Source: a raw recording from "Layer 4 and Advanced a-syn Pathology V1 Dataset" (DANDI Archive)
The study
Alpha-synuclein preformed fibrils, which seed Lewy-like aggregates, were injected into mouse primary visual cortex (V1), and neuronal calcium was imaged there in vivo: in layer 4 of Scnn1a-Cre:GCaMP8s mice at 3-6 months, and in Thy1-jRGECO1a mice at an advanced stage, 11-13 months.

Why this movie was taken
It is one of many recordings collected to follow activity, here a spontaneous run in live Thy1-jRGECO1a mouse 1218, 11 months after injection. The file does not say whether this mouse got fibrils or was a control. Two-photon imaging shows jRGECO1a, a red calcium indicator in excitatory neurons that brightens when they fire; it does not label aggregates. Left: fluorescence, fixed contrast. Right: same field, dF/F above each pixel's 30th percentile in this clip, black 0% to white +47%; fine speckle is noise and embossed edges are tissue motion. The clip is raw frames 1852-2451 of 3000 (10 per second), four averaged per frame: 150 frames, 0.4 s apart, 0 to 59.6 s. Frames were rigidly aligned and smoothed in space and time, so brief or faint events are blunted. Scale and depth are not given; the view may be rotated or mirrored. No stimulus is stated.

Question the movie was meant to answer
What spontaneous calcium activity, if any, occurs in this field, where and when?

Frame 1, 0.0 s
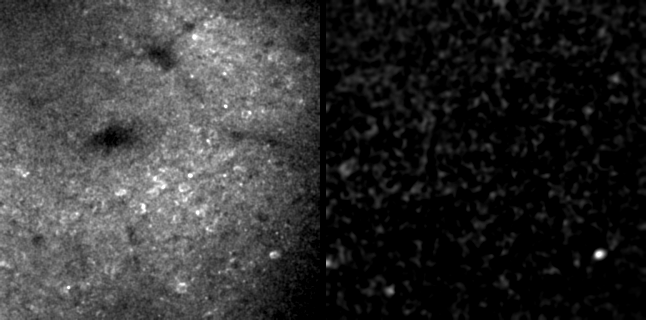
Excitatory neurons of mouse V1 are mostly quiet here, but at least one is probably already active. These cells express jRGECO1a under the Thy1 promoter. When a neuron fires, calcium enters through voltage-gated channels, binds the indicator and brightens it; the signal fades as calcium is pumped out, with a half-decay of about 0.11-0.18 s measured in V1 of Thy1-jRGECO1a mice [PMC6181368]. That is shorter than one frame here, so a rise held well beyond a second implies continued spiking. Several somata appear as rings, most clustered below the larger vessel, as expected when the indicator fills cytoplasm but largely spares the nucleus. Dendrites and axons too fine to separate probably supply the surrounding haze, while the dark gaps are probably blood vessels, which carry no indicator. Small, steady bright dots could be processes or indicator held in lysosomes, known in these mice [PMC6181368]; they cannot be read as alpha-synuclein aggregates.

With no stimulus stated, the recording asks which cells fire spontaneously, and whether alone or together. A compact soma near the dim edge, apart from the main cluster, stands far above its own baseline and is also bright in raw fluorescence, so it was probably caught mid-transient, its onset unseen. A few other spots are weakly raised, near noise, while the clustered ring-shaped somata sit near baseline: brightness there reflects expression or resting calcium rather than current firing.

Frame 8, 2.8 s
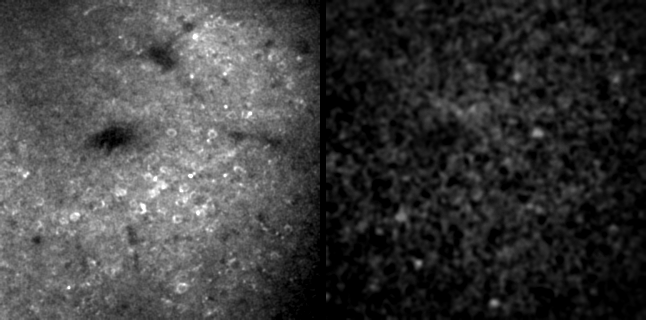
Individual excitatory neurons fire at staggered times rather than as one synchronous population. The dim-edge soma stays strongly raised to 0.8 s, falls through 1.2 s, is weak by 1.6 s and is near baseline by 2.0 s. That decline supports the earlier reading of a calcium transient: spiking probably went on for about the first second, then stopped or slowed, and calcium was cleared.

Meanwhile a second cell beside the larger vessel begins to brighten at 0.4 s, is brightest at 0.8 s and has faded by 1.6 s, so a short burst of spikes is likely. A ring-shaped soma beside the smaller vessel is modestly raised by 1.6 s and stays so through 2.8 s, perhaps from sparse repeated firing. A few other cells are weakly raised.

Faint, diffuse signal between the somata rises to a small peak near 1.2 s, dips at 2.0 s and is rising again by 2.8 s. The neuronal rings keep their contrast, so a change of depth is not needed to explain it. Activity in many dendrites and axons could, but the larger vessel's dark core brightens at 1.2 s in about the same proportion as the tissue, so light from other depths or a field-wide brightness change may contribute.

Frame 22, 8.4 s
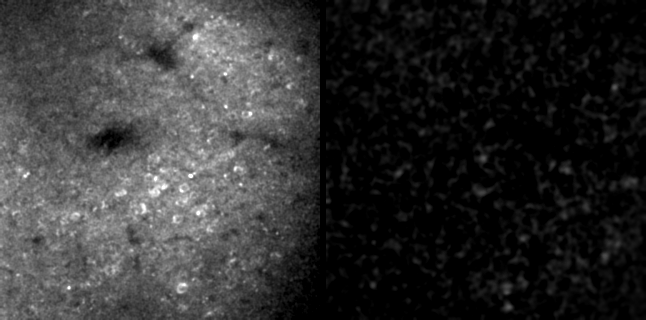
Firing stays sparse and staggered, with one cell standing out. A ring-shaped soma well apart from the main cluster, on the side away from the larger vessel, is near baseline at 6.4 s and strongly raised at 7.2-7.6 s, when its ring also brightens in raw fluorescence. A burst of spikes is the likely cause. It falls through 8.0 s to near baseline by 8.4 s while its ring stays visible, as calcium clearance predicts.

Other cells keep their own timing. One between the cluster and the far margin is briefly raised at 3.2 s, and a soma at the field margin on the larger vessel's side is raised from 3.2 to about 5.6 s. A cell at the cluster's far flank is modestly raised over much the same span, probably through repeated firing. The soma beside the smaller vessel has faded by 3.6 s. An elongated source between the two larger vessels and the bright tissue beyond them peaks at 5.6 s, and the dim-edge soma is weakly raised then and again at 7.6 s.

Diffuse signal between somata peaks near 3.2-3.6 s and again, more weakly, at 7.2 s, then subsides. Around the cluster the first peak is about twice the rise in the vessel's core and the rings keep their contrast, so shared activity in fine processes fits it better than a focal shift.

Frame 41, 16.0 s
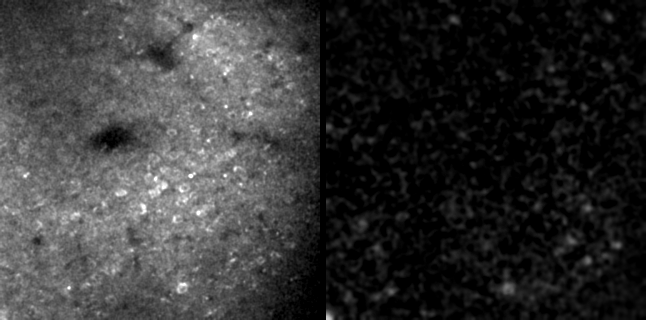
Excitatory neurons keep firing sparsely and at separate times, and two cells already seen active fire again. The burst cell of 7.2-7.6 s is strongly raised once more at 10.0-10.4 s, is weaker at 10.8 s and is near baseline by 11.2 s, a second short burst. It is weakly raised again at 16.0 s.

The field is almost silent from about 11.2 to 12.4 s. Then the dim-edge soma, the cell caught active when the clip began, gives the strongest transient of this interval: near baseline at 12.4 s, rising at 13.2 s, brightest at 14.0 s, also in raw fluorescence, and down to weak levels by 14.8 s, as expected when calcium is cleared after firing stops. A close neighbour is weakly raised beside it and fades less, perhaps through shared input, though one pairing cannot show that.

Diffuse signal and scattered spots rise together at 9.6-10.0 s and are gone by 11.2 s. Rings stay sharp, so tissue movement is unlikely, but the larger vessel's core brightens about as much as the tissue, so this could be a brief wave in fine processes or a small field-wide brightness change. A bright field corner from 12.4 s may be an edge effect.

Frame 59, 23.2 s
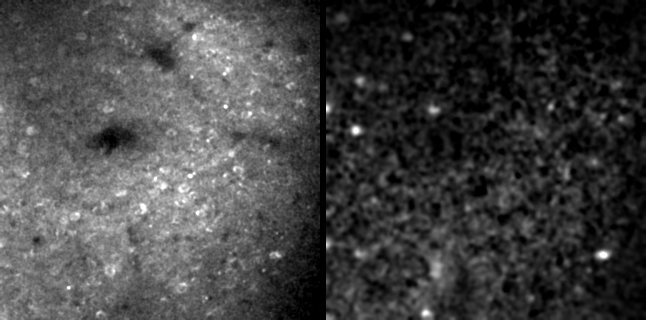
Two things happen here: one excitatory neuron fires repeatedly, then much of the field brightens at once. The dim-edge soma, the same cell that fired at 13.6-14.0 s, peaks at 17.6 s, again at 19.2 s, and most strongly from 22.0 s, staying high to 23.2 s. It falls only partly between these peaks, as successive bursts would produce when each adds calcium before the last has fully cleared; the last hold suggests more than a second of sustained spiking. The burst cell is near baseline by 17.2 s.

Between 22.0 and 23.2 s, several scattered somata and the diffuse signal rise together, more strongly on the side away from the larger vessel. However, rings appear around the larger vessel where none were visible while some cluster rings fade by 23.2 s, so a focal shift has begun and probably accounts for part of it. Running can both move the brain in depth and raise activity in V1 [PMC7318612], but nothing here records behaviour. One soma at the field margin had already been weakly raised on and off since about 16.4 s, making real firing more likely there.

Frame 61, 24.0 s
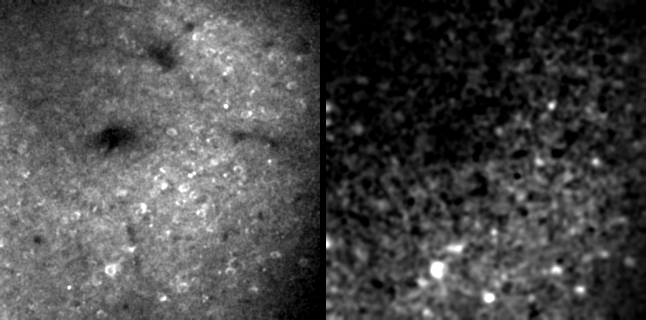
One excitatory neuron brightens strongly while the apparent population activity around it looks increasingly like a change of focal plane. A large ring-shaped neuron on the cluster's side away from the larger vessel has only a hazy rise at 23.2 s, is strong at 23.6 s and stronger still at 24.0 s. It is not the burst cell of 7.2-10.4 s, whose own ring lies well to one side and stays visible without a comparable rise. The large neuron's ring also becomes thicker and sharper, so firing and a better-focused view of the cell cannot be separated. An elongated source beside it rises in step and could be a neighbouring cell or process.

The dim-edge soma drops to modest by 24.0 s. Spiking probably slowed or stopped, but many rings are losing contrast, so defocus may hasten the fall.

Somata around the larger vessel fade as rings and compact bodies emerge toward the field margin and the dim edge, and diffuse signal falls on the vessel side while rising on the other. About a tenth of the brightest structures have now lost over 40% of their contrast. This weakens the suggestion of population activity at 23.2 s: tilted or axial tissue movement explains much of it, without excluding firing in some cells.

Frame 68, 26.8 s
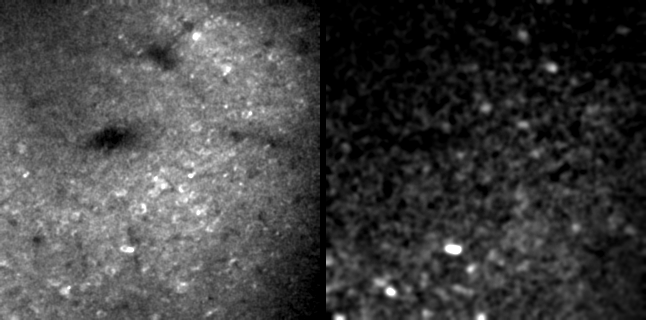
Signal passes to other excitatory neurons, but tissue movement decides part of what can be seen. The large ring-shaped neuron stays strong to 24.8 s, is fading at 25.2 s and is nearly gone by 25.6 s, its ring dimming too, while rings toward the dim edge blur together. Defocus therefore probably hastens its loss, and its calcium decay cannot be timed. Several somata near the field margin and dim edge, unseen before 23 s, also brighten strongly while the plane is displaced, so their appearance may owe more to refocusing than to firing.

The elongated source, already strong at 24.0 s, climbs further from 25.2 to 26.8 s and now shows a small ring beside a bright spot. That separates it from the large neuron's course and favours a neighbouring soma; firing probably sustains it, though refocusing may have boosted its rise.

Clearer transients come as the plane returns. A soma beyond the second large vessel is raised at 26.0-26.4 s and weaker by 26.8 s, while a soma abutting a small steady dot, farther from the cluster, rises from 26.0 s and is very strong at 26.8 s, a likely new burst. Diffuse signal falls meanwhile from its peak near 24.8 s, so firing again looks sparse and staggered.

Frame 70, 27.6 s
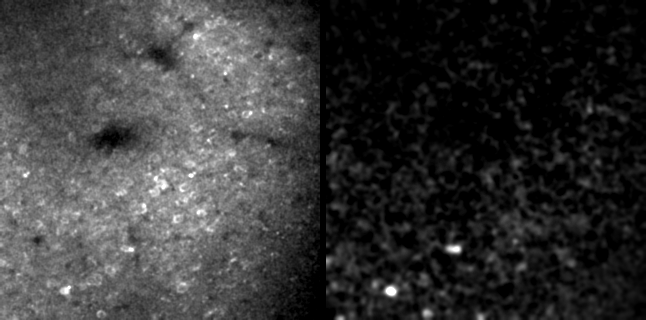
Two excitatory neurons outlast most of the field and then diverge, one probably still spiking while the other's calcium falls. The soma abutting the small steady dot stays at its brightest from 27.2 to 27.6 s, about 90% above baseline, and is also bright in raw fluorescence. A signal held this long, while most of the field dims, points to continued spiking, because the indicator's own decay is too fast to hold it.

The elongated structure, a small ring with a bright end, is still very strong at 27.2 s, then weaker and narrower by 27.6 s, with the ring end fading more. Calcium clearance after firing slows or stops would produce this fall. The cluster's rings have nearly regained their usual contrast, so only the last of the focal return could contribute.

The soma beyond the second large vessel is only faintly raised by 27.2 s and near baseline by 27.6 s, completing its transient, while a few somata at the field margin fade from strong levels. Diffuse signal also drops, most clearly by 27.6 s, so population-wide firing is not evident; with the plane almost restored, less activity in fine processes and the end of the focal shift could both contribute.

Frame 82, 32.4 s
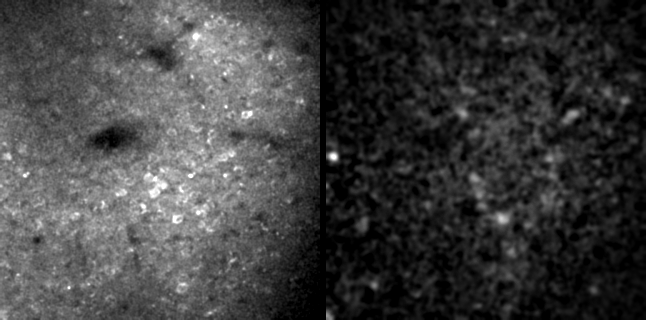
Firing winds down to a near-silent spell, then several excitatory neurons and the surrounding fine processes become active again. The elongated structure is only weakly raised by 28.0-28.4 s, completing its fall. The soma abutting the small steady dot remains strong at 28.8 s, then declines through 29.2 s to weak at 30.0-30.8 s and near baseline by 31.6 s. Cluster rings stay sharp throughout, so focus does not explain this gradual decline. It far outlasts the indicator's own decay, suggesting that spiking tapered off over about 2 s rather than stopping at once. Another soma, near the margin beyond the second large vessel, gives a brief transient at 28.8 s.

From 31.6 s diffuse signal rises across much of the field, and a ring-shaped soma in the cluster brightens, also in raw fluorescence, and stays raised at 32.4 s. By then a soma at the field margin on the larger vessel's side is strongly raised, probably by a new burst. Other spots differ between 31.6 and 32.4 s. With the rings unchanged, this fits a modest shared rise in activity with staggered firing.

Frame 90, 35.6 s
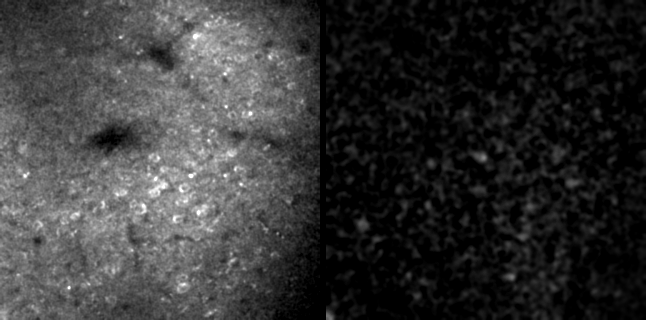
The shared rise in excitatory activity peaks, then gives way to single-cell bursts and a quieter field. At 32.8 s diffuse signal and several somata in and around the cluster are raised together, most more strongly than at 32.4 s, supporting a short episode of co-activity. The somata are mostly near baseline by 33.6 s, while the diffuse signal fades more slowly, until about 34.8 s. Rings keep their contrast, so focus is not the cause; but the larger vessel's dark core brightens too, in similar proportion, so part of the diffuse rise may be light from other depths or a field-wide brightness change.

Other cells keep their own timing. The field-margin soma stays strong to 33.6 s and is weak by 34.4 s, as calcium is cleared. One soma between the cluster and the burst cell is strong at 32.8-33.2 s and fading by 33.6 s. A cell just beyond the burst cell, not seen firing before, is strong at 33.6-34.0 s and weaker by 34.4 s, a short burst. Two adjacent small spots toward the dim edge peak at 34.4 s and vanish by 35.2 s, possibly parts of one cell.

By 35.6 s cluster rings remain visible, so the quiet probably reflects little firing.

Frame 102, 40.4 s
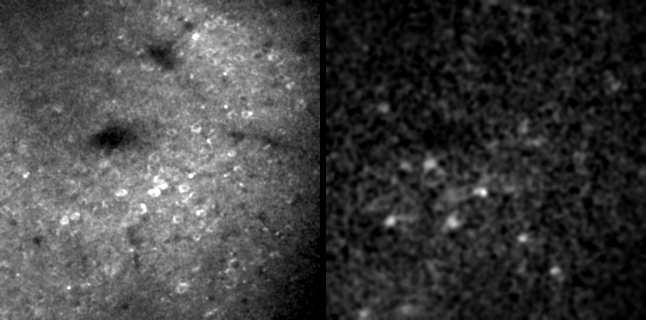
Excitatory neurons first fire singly, fall nearly silent, then many become active at once. A neuron immediately beside the burst cell, its smaller ring lying next to the burst cell's ring, is near baseline at 36.4 s, strong at 37.2 s, brightest at 37.6 s, still raised at 38.0 s and weak by 38.8 s. Both rings are visible together and the burst cell's own signal hardly changes, so this is a close neighbour giving a short burst.

A bright soma within the cluster is modestly raised at 37.2-38.0 s, near baseline at 38.8 s, weakly raised at 39.6 s and strong at 40.4 s, suggesting renewed spiking. Cluster rings remain visible through the 38.8-39.6 s lull, so few cells were probably firing.

At 40.4 s diffuse signal and several separated somata rise together, including one at the cluster's flank that also brightens in raw fluorescence. The diffuse rise is stronger around and beyond the cluster than on the upper side of the larger vessel. Existing rings keep their contrast, so this looks like another brief shared episode rather than a change of focal plane.

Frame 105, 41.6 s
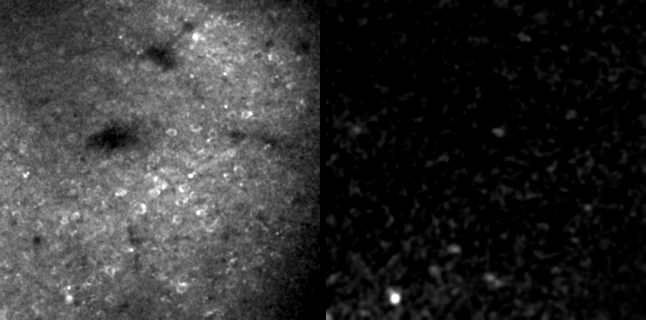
A brief episode of shared activity ends, leaving one excitatory neuron firing strongly. At 40.8 s diffuse signal is highest, and the flank soma, a cluster soma and one toward the dim edge hold or strengthen, while a spot at the cluster's edge and a soma below the larger vessel already weaken. A soma near the field margin beyond the small steady dot is brightest of all and fades by 41.6 s. These different courses show staggered firing within the episode. Tissue around the cluster rises about 10% while the larger vessel's core hardly changes and rings keep their contrast, so movement or a field-wide brightness change is a poor explanation. Most cells are weak by 41.2 s and near baseline by 41.6 s.

A compact soma a little farther from the small steady dot than the long-lasting cell of 26.8-28.8 s, and distinct from it, then takes over: raised at 40.8 s, it is very strong at 41.2 and 41.6 s and newly bright in raw fluorescence, so a burst is likely. A ring-shaped soma between the larger and smaller vessels peaks at 41.2 s and fades although its ring stays visible, consistent with a short transient.

Diffuse signal collapses first on the vessel side and lingers around the bursting soma, as fewer active processes would produce.

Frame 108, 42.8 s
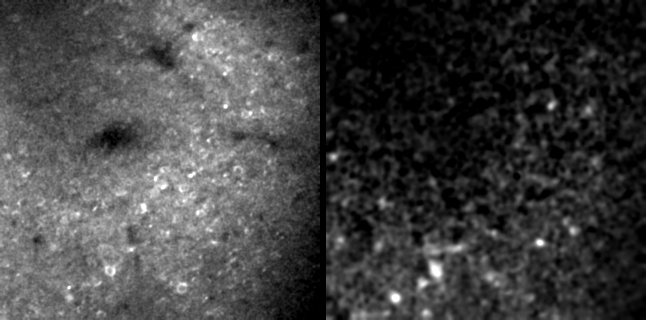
Excitatory neurons are nearly silent at 42.0 s except for the farther soma beside the small steady dot, and then other cells and the surrounding neuropil brighten. That soma stays strongly raised to 42.8 s, a little below its 41.6 s peak. Because the indicator decays within a few tenths of a second, spiking has probably continued at a reduced rate.

Between it and the cluster, the large ring-shaped neuron seen at 23.6-24.8 s is near baseline at 42.0 s, modest at 42.4 s and very strong at 42.8 s, with its ring also bright in raw fluorescence. A new burst is likely, but its ring again thickens as it did during the earlier plane change. A compact spot toward the dim edge is also strong by 42.8 s, while a smaller source between them is modestly raised at 42.0-42.4 s and then weakens, so timing is still staggered.

Diffuse signal rises mainly away from the larger vessel. Shared activity may contribute, but by 42.8 s a large ring emerges near the bursting neuron and rings elsewhere begin to lose contrast, so tilted tissue movement has probably started again and exaggerates both this rise and the new burst.

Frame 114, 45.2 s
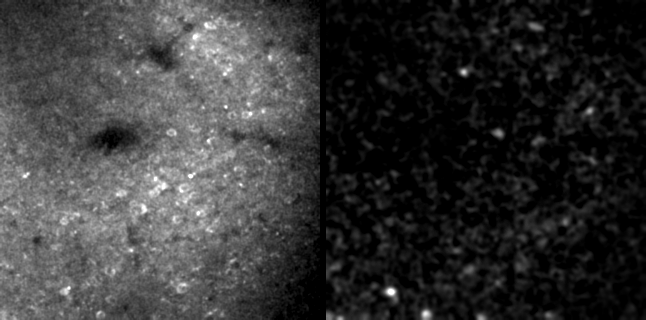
Excitatory neurons brighten in a staggered relay while the tissue shifts in depth, then the field falls nearly silent. Diffuse signal builds through 43.6-44.0 s and is largely gone by 45.2 s. At 43.2-44.0 s up to a sixth of the brightest structures lose over 40% of their contrast, and the view resembles that of 23.6-24.8 s, so the focal plane has probably moved the same way again. Refocusing therefore explains part of this episode.

The relay also repeats. The large ring-shaped neuron is strong at 42.8-43.2 s, falls to modest by 44.0 s and is gone by 45.2 s. The elongated structure beside it, the one active at 25.2-27.2 s, peaks later, at 43.2-44.4 s. The soma abutting the small steady dot, the long-lasting cell of 26.8-28.8 s, comes last, strong from 44.4 to 45.2 s, as the farther soma beside the dot fades. A repeated firing order could give this; so could the plane moving out and back along one path, though the last cell remains bright after most rings have returned, which favours real firing there.

Two adjacent spots toward the dim edge peak near 43.6 s. A ring-shaped soma between the larger and smaller vessels is strong at 44.4-44.8 s and weaker by 45.2 s; refocusing may have exaggerated its onset.

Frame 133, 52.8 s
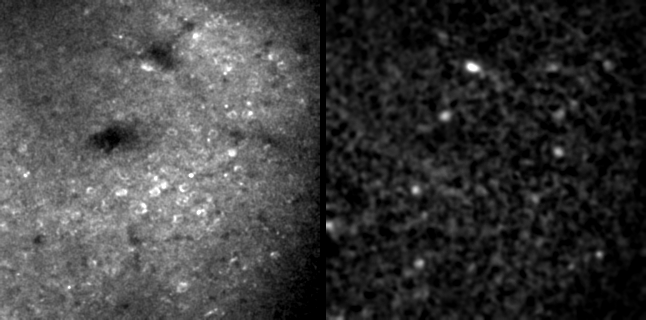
Excitatory neurons fall nearly silent, then resume firing singly before several become active together. The soma abutting the small steady dot is weak by 46.4 s and gone by 47.6 s. A soma on the larger vessel's side, lower than the cluster, is raised at 46.4-47.6 s and then fades. At 48.8 s almost nothing rises although cluster rings stay visible, so this lull probably reflects little spiking. The dim-edge soma, quiet or only weakly active since 24 s, is raised at 46.4-47.6 s, again at 49.6-50.4 s and at 52.8 s, suggesting intermittent firing.

A small diffuse rise passes at 49.6 s. Two somata beyond the smaller vessel are strong at 50.0-50.4 s and near baseline by 51.6 s, short transients perhaps sharing input. A soma just below the smaller vessel goes from weak at 51.6 s to strong at 52.8 s, bright in raw fluorescence too, so a burst is likely.

By 52.8 s diffuse signal has risen again, an elongated source against the other large vessel is very strong, and several scattered somata are raised. Existing rings keep their contrast, so this co-activity is unlikely to come from refocusing, although cells still differ in strength and timing.

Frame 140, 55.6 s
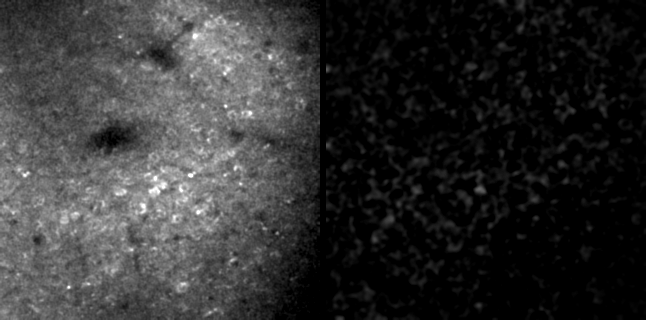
Excitatory neurons finish a brief cluster of bursts and the field then falls nearly silent. The soma just below the smaller vessel strengthens through 53.2-53.6 s, and one on the vessel's opposite side jumps to very strong at 53.2 s, then is weaker by 53.6 s. Overlapping bursts are likely, perhaps from shared input. Both are near baseline by 54.4 s, the first having outlasted the second. Neighbouring rings keep their contrast, so both falls are best read as calcium clearance.

The elongated source by the other large vessel is already weaker at 53.2 s and gone by 53.6 s along with its raw patch, a transient of about a second. As these fade, a few somata between the vessels and around the cluster rise modestly at 53.6-54.4 s, so firing passes on to other cells.

Diffuse signal peaks at 53.2 s and falls to almost nothing by 55.6 s, most of all toward the dim edge. The cluster's cells remain as sharp as before, so the lull probably reflects a real fall in firing and in the activity of fine processes.

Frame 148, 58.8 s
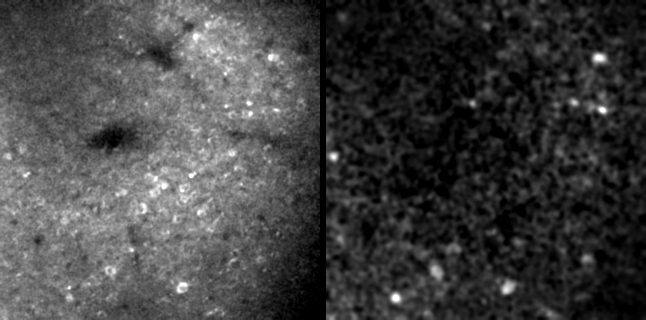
Excitatory neurons stay nearly silent until about 57.6 s, then one fires strongly and several others follow. During the lull many cluster rings are still visible, so low firing is likely. Only weak rises break it, including a small source beyond the smaller vessel at 56.0-56.8 s and the soma just below that vessel at 57.6 s.

The burst cell of 7.2-7.6 and 10.0-10.4 s fires again: near baseline at 57.6 s, it is very strong at 58.4 s and somewhat weaker by 58.8 s. Its ring was already visible beforehand and brightens in raw fluorescence, so a burst with calcium already starting to clear is more likely than refocusing. By 58.8 s four more sites are strong: a soma and a small spot beyond the smaller vessel, the field-margin soma last strong at 32.4-33.6 s, and the farther soma beside the small steady dot, the cell active at 41.2-43.2 s. A second small spot beyond the vessel and the large ring-shaped neuron are raised more modestly.

Diffuse signal rises with them, consistent with another shared episode. Most rings keep their contrast; at most a slight local shift below the cluster accompanies it. The larger vessel's core also brightens, so the diffuse part is less certain than the somata.

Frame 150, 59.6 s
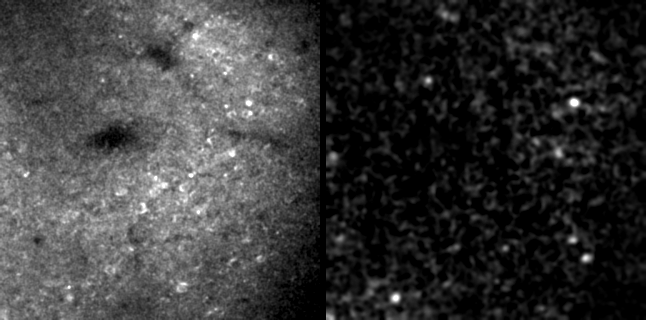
The brief shared episode breaks up into single-cell activity, with each excitatory neuron again on its own course. The burst cell is weak by 59.2 s while its ring is still visible, supporting calcium clearance after a short burst. The soma beyond the smaller vessel and the field-margin cell stay strong to 59.2 s and are weak by 59.6 s.

The two small spots beyond that vessel diverge: one becomes very strong and bright in raw fluorescence while the other fades and is gone by 59.6 s, so they probably belong to different cells or processes. The farther soma beside the small steady dot stays strong, suggesting continued spiking. Toward the dim edge, a compact source strengthens steadily and a weaker neighbour appears.

Diffuse signal falls by about half, as less activity in fine processes would produce. Rings look rougher at 59.6 s, but the final frame is noisier, so this is weak evidence of movement. The clip ends as it mostly ran: sparse, staggered firing, with brief shared episodes whose size remains uncertain.

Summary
Thy1-jRGECO1a excitatory neurons in V1 report firing indirectly: spikes admit calcium, the indicator brightens, and the signal fades as calcium is cleared, with a half-decay of about 0.11-0.18 s in V1 of such mice [PMC6181368]. In this field most somata stayed near baseline while single cells fired at staggered times, and several fired more than once. A soma near the dim edge was strong at 0-0.8, 13.6-14.0, 17.6, 19.2 and 22.0-23.2 s, with weaker rises later. A ring-shaped burst cell fired at 7.2-7.6, 10.0-10.4 and 58.4-58.8 s. Of two somata beside a small steady dot, the nearer was strong at 26.8-28.8 and 44.4-45.2 s, the farther at 41.2-43.2 and 58.8-59.6 s. Many other transients lasted about 1-2 s, as expected for short bursts; the nearer dot-side soma declined over about 2 s, suggesting spiking that tapered.

Lulls came near 11.2-12.4, 38.8-39.6, 46.0-46.4, 48.8 and 55.6-57.2 s, with rings still sharp. Between lulls, diffuse signal and several somata rose together, most clearly near 3.6, 23-26, 32.8, 40.8, 43.6, 53.2 and 58.8 s. Only at about 23-26 and 43-44.4 s did many rings lose contrast as others appeared, so tissue movement inflated those two episodes but not clearly the rest.

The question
Spontaneous activity occurs: sparse, staggered somatic transients across the field, inside and outside the cluster, separated by lulls. The movie answers this partly. Individual firing is clear where a ring brightens and fades while remaining visible, as at 58.4-59.2 s, or where one soma changes alone, as at 0.0-2.0 and 13.2-14.8 s. Population co-activity is less certain. The episode at 40.4-41.2 s supports it best: several somata and about 10% brighter tissue around the cluster, with rings sharp and the larger vessel's core unchanged. At 32.8 s somata rise too, but the vessel core brightens with the tissue, so part may be a field-wide change. At 23-26 s rings appear and vanish with the signal. Smoothing and focal shifts prevent reliable counts, spike timing or firing rates. Without a known treatment or a control comparison, nothing here can be attributed to alpha-synuclein pathology.

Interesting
1. A few neurons carry much of the visible firing. The dim-edge soma has at least five strong peaks in the first 24 s, and the burst cell three bursts; each returns to within about two pixels of the same place, so identity is fairly secure. Tracking all 3000 frames would show whether this minority stays the same.

2. The two focal excursions resemble each other, and during both the large ring-shaped neuron, its elongated neighbour and the nearer dot-side soma brighten in the same order. A repeated firing sequence or the plane travelling the same path could explain this. The path is the simpler explanation for the first two, while the third stays bright after focus recovers. Running moves the brain by several microns in depth and also raises V1 activity [PMC7318612]; that is a plausible cause, but behaviour is not recorded. Running records and a calcium-insensitive structural marker would separate these.

3. Several small dots persist while nearby rings come and go. They could be indicator in lysosomes, known in these mice [PMC6181368], vertically running apical dendrites cut across and therefore tolerant of axial shifts, or age-related lipofuscin. Confidence in any one is low. A z-stack, spectral imaging and lysosomal staining would distinguish them.

